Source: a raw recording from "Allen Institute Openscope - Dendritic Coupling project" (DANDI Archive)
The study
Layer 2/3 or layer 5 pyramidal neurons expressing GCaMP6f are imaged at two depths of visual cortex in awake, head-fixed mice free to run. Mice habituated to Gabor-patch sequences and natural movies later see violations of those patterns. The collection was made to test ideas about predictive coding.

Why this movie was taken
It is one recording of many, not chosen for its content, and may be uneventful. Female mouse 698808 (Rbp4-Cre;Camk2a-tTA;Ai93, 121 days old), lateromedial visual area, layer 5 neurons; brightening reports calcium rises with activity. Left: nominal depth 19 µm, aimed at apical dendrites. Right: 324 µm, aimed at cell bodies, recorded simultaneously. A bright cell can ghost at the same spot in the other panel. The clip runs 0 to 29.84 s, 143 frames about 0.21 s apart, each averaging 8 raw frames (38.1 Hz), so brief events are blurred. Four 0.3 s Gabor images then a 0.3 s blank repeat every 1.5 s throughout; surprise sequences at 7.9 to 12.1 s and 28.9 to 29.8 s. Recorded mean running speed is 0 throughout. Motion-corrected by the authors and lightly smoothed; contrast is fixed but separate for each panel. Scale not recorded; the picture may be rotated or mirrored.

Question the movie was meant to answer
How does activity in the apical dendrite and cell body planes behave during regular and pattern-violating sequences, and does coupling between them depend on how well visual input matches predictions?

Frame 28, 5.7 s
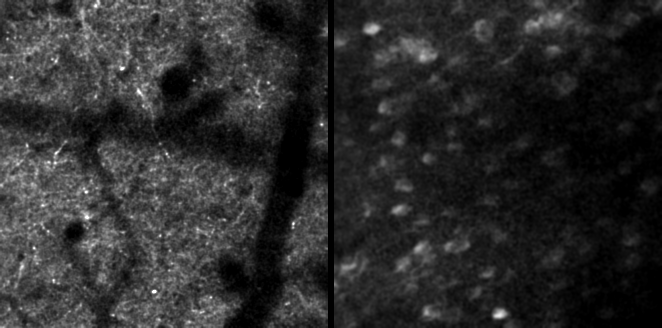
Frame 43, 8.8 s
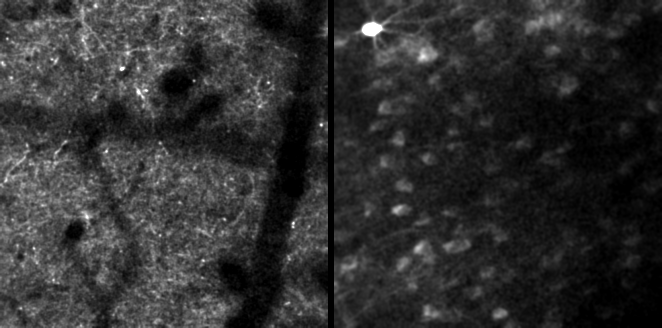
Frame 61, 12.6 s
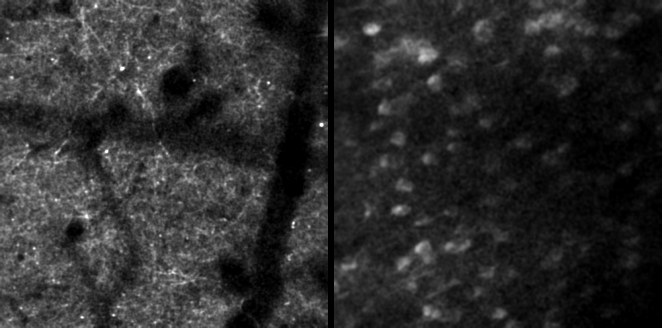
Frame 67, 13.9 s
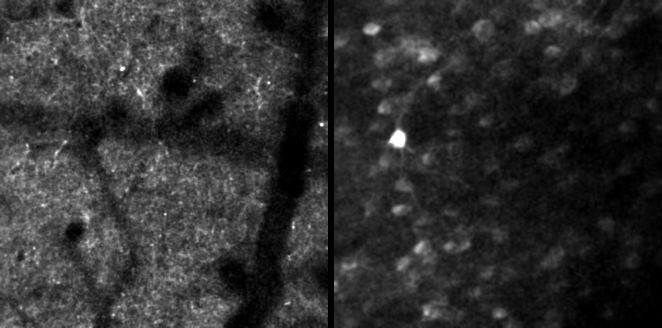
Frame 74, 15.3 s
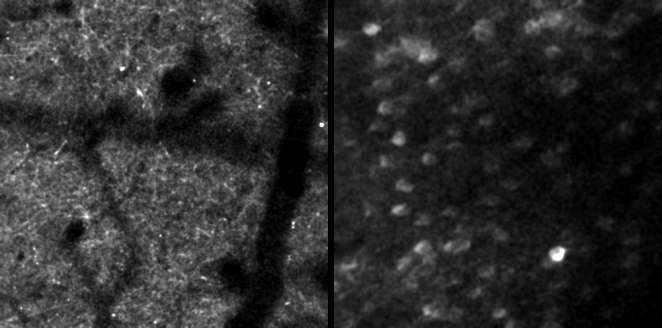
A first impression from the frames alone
A deep neurite and several tuft branches share a double calcium event. Seen: both rise at 10.5 to 10.7 s, dip near 10.9 s and rise again near 11.1 s, at positions that do not match between planes, so a ghost cannot explain it. The notes report that some of the same branches light with this neurite in other recordings of this mouse. Inference: they probably belong to one neuron, making this the best candidate for measuring coupling here. It occurs within the surprise run, but the pairing recurs in regular sequences elsewhere.

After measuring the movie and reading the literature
Deep dendrite and surface branches fire together
A short stretch of dendrite about 0.3 mm deep and four separate sites near the brain surface brighten together in a double pulse, and in all 15 of its events in a second recording at least one of those sites joins in, so they probably belong to one nerve cell, although this was not traced.

The double event is real, but the deep structure was misplaced, and identity cannot be proved: tracing the process in a z-stack was not possible.

At 10.5-11.3 s a short neurite in the upper right of the deep plane brightens, dips for one 0.21 s frame and brightens again. Four tuft sites, including a beaded branch, follow it. The conspicuous lower deep neurite fires during the dip and has no tuft partner. Mirror positions are flat and neither movement nor focus explains the dip.

Of 80 active deep sites, this neurite matches the tuft best, 0.88 against 0.33 for the next. Raw correlation alone is unsafe: at the same coordinates in another mouse it is 0.83, because the whole field fluctuates. After removing field means it falls to 0.19 there, but stays 0.90, 0.88 and 0.76 in this mouse's three movies, above all displaced placements.

The counts limit the claim. In this movie only the two peaks of the double event, of eight deep peaks, light all four sites, and three small peaks light none. At 118 days all 15 deep events light at least one site and 10 light all four. At 92 days there is one clear shared event; without it the correlation is at background, and another cell body fires in it. The strong repeat is therefore one of two movies.

The best reading is one layer 5 neuron at two depths, about 80%, less for individual branches. The main rival is similarly tuned neighbours, because the 118-day events lock to the repeating stimulus. Event amplitudes there correlate only moderately between neurite and branches (0.43-0.69).

In one large 118-day event the beaded branch barely moves while the other sites rise. This is a single clear case. It could be branch-selective recruitment or a branch of another cell; cause and mechanism are untested.

Averaging eight raw frames blurs timing: it could hide a lag or merge brief events, but cannot create a match confined to these separate sites (inference). The main movie was smoothed but not denoised; the repeats were denoised by the authors, which could shape weak events. Single planes cannot show whether branches join. The excerpts are short, and the main regions were drawn on the event itself; the 118-day movie is the held-out test.

Nothing shows that surprise changes coupling. No paper on this dataset was found. The nearest paper opened, PMC6974354, already shows tuft-wide events coupled to trunk and soma in traced V1 neurons, with rare, small branch-specific events. What is left as new is a trackable pair in densely labelled LM and one partial tuft failure in a large event.

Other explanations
1. Different, similarly tuned neurons (about 16% for the whole group; higher for T_a or T_d alone). For: stimulus locking and branch dissociation at 118 days, another cell body active in the 92-day event. Against: same four sites and neurite recur; main-movie double event without 1.5 s locking.
2. Field-wide brightness or motion common to both planes. It does create high raw r in another mouse (0.83). Against: residual r stays 0.76-0.90 here and falls to 0.19 there; another deep neurite peaks in the dip. <2%.
3. Crosstalk (<1%): positions differ and mirror ROIs are flat.
4. Chance (<1% for the main and 118-day pairing): checks.
5. Lower deep neurite as partner: rejected.

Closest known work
Nearest, PMC6974354 (opened in passages): traced, sparsely labelled V1 layer 5 neurons. Same: widespread tuft events (sibling branches r = 0.92) coupled to trunk and soma; branch-specific events rare (3.8%, 0.8% at a lower threshold) and small. Left as new: an LM, densely labelled, inferred pair seen again in another session, and one branch nearly failing in 1 large event.
PMC10860604 (opened in passages): same stimulus family, separate dendrite and soma recordings.
PMC13537764 (opened in passages): dense frontal labelling precluded tracing; authors expect mostly global or hemi-tree events and cite Otor et al. 2022, which I did not open.
PMC10192216 and PMC11677229 (abstracts only): multi-day soma/dendrite data; tuft-wide layer 5 spikes in barrel cortex.

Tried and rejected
Lower deep neurite as partner. Ghosting. Motion or focus as the cause of the dip. 1.5 s locking in the main movie: unremarkable. Field-wide stimulus light at 118 days: field means vary about 2 display-scaled raw units against 78 for the neurite. Raw cross-plane correlation as proof of pairing: rejected, since it is high in another mouse; field-corrected values used. Strong independent repeat at 92 days: withdrawn. A second deep source for T_a: after removing the neurite's signal the best site is elsewhere (r 0.37 main, 0.66 at 118 days, at the panel edge), not resolved. Lag: zero at frame resolution. In the automatic 118-day ranking, capped at 80 sites by peak z, the neurite's own site was not among the top six listed, so that ranking is not a test there.

